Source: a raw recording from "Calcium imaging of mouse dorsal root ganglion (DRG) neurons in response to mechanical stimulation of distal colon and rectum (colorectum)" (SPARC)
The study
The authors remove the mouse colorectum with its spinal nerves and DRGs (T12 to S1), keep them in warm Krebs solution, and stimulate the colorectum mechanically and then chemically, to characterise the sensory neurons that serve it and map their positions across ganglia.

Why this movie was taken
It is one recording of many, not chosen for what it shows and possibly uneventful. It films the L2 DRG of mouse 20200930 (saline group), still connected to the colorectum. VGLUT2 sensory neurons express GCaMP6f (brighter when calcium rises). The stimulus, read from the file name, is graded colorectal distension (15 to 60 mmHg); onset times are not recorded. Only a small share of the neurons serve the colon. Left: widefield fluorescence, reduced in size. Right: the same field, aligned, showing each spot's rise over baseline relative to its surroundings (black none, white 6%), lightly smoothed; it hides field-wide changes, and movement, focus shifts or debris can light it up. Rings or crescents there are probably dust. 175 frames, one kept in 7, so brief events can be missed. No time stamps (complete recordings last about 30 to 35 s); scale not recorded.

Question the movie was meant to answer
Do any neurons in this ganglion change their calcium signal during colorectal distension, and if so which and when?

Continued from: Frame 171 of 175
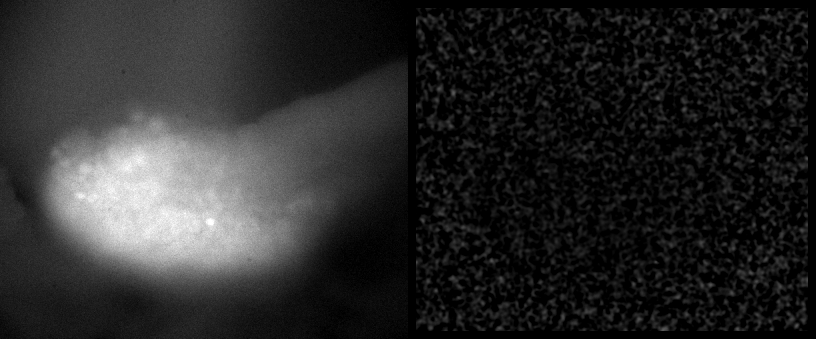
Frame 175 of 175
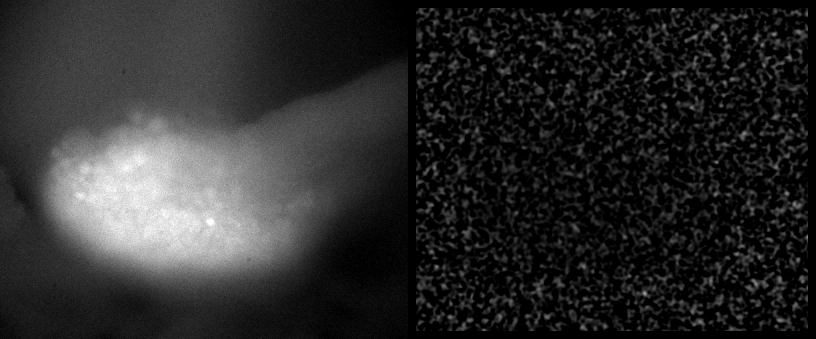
The ganglion's neurons end the recording at rest, with no soma gaining a clear calcium signal and the intermittently firing small cell quiet. In the last frame the flicker strengthens across the whole map, most over the dim tissue outside the cell mass. Calcium would rise within individual cells, so this is noise, perhaps because smoothing has fewer frames to average at the end of the movie.

Over the full recording, the ganglion was displaced four times, for about 24 frames each and farther each time, which probably marks the four pressure steps. No well-resolved neuron raised its calcium in step with them. The one active cell fired weakly and intermittently in and after the first displacement, was silent through the other three, and gave its clearest transients near frames 140 and 160, after the last. It is probably a spontaneously active neuron, though an after-effect of distension cannot be ruled out. The visible L2 neurons probably include few or no strongly driven colonic afferents, but sparse firing, brief events between the kept frames and responses in deep cells could have been missed.

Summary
The L2 ganglion houses sensory somata whose peripheral axons can reach the colorectum. Stretch that brings those endings to threshold should send spikes to the soma, open calcium channels and brighten GCaMP6f, low-threshold afferents first. Over roughly 30 to 35 s the ganglion was pulled toward its upper margin four times, relative to fixed dust, at about frames 10 to 33, 42 to 65, 75 to 98 and 107 to 131. Each pull lasted about 24 frames (4 to 5 s) and the pulls grew, the last being much the largest. This matches the 5 s steps of 15, 30, 45 and 60 mmHg used in earlier work on a similar preparation (PMC6513768), so the pulls probably date the stimulus. The visible neurons mostly stayed at rest through them. One small cell in the crowded body was weakly active between about frames 13 and 41, silent through the last three pulls, and fired two clear transients afterwards, at 140 to 145 (about 24 to 29 s) and 157 to 164 (about 27 to 33 s). The very bright deep cell carried a faint early excess that faded over the first 7 to 8 s.

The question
Yes, one neuron probably changed its calcium, but not in a way that follows distension. The small cell brightened by about 2 to 4% on a small bright body in the raw image, moved with the tissue rather than the dust, and rose and decayed like GCaMP6f after brief firing. It signalled in and after the first presumed step (frames 26 to 40), was silent at 64, 90 and 120, when presumed pressures were higher, and peaked at 141 and 160, after the last release. A low-threshold afferent should fire at every step and a high-threshold one at the higher steps, so spontaneous firing is likelier, with an after-discharge possible. No other resolved neuron showed a convincing response. Brief events between kept frames, or weak responses in deep cells, could have been missed, so colonic afferents are not excluded.

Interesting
1. The ganglion's movement probably records the stimulus. A companion recording of the same ganglion at another depth shows four growing pulls at nearly the same frames, and a mucosal shear recording from another mouse does not. Confidence that the pulls mark pressure steps is high, lower for the exact pressures. Log pressure with the images, and slacken the nerve to test whether it carries the pull.

2. The small cell fires without following pressure. The same place is also active in the companion recording, but at a different time, near the end of the second pull. That supports a real neuron (confidence fairly high) and argues against a fixed off-response (moderate). Extract its trace from every original frame, record without distension, and retrograde-label colonic neurons.

3. The very bright deep cell gave no clear transient. High expression seems likelier than firing, but raised resting calcium or injury is possible, and the raw image saturates on it. Confidence that it had no large transient is moderate, low about the cause. An unsaturated exposure, ratiometric or lifetime calcium imaging and a viability dye would separate these, and a depolarising pulse would show whether it can still respond.

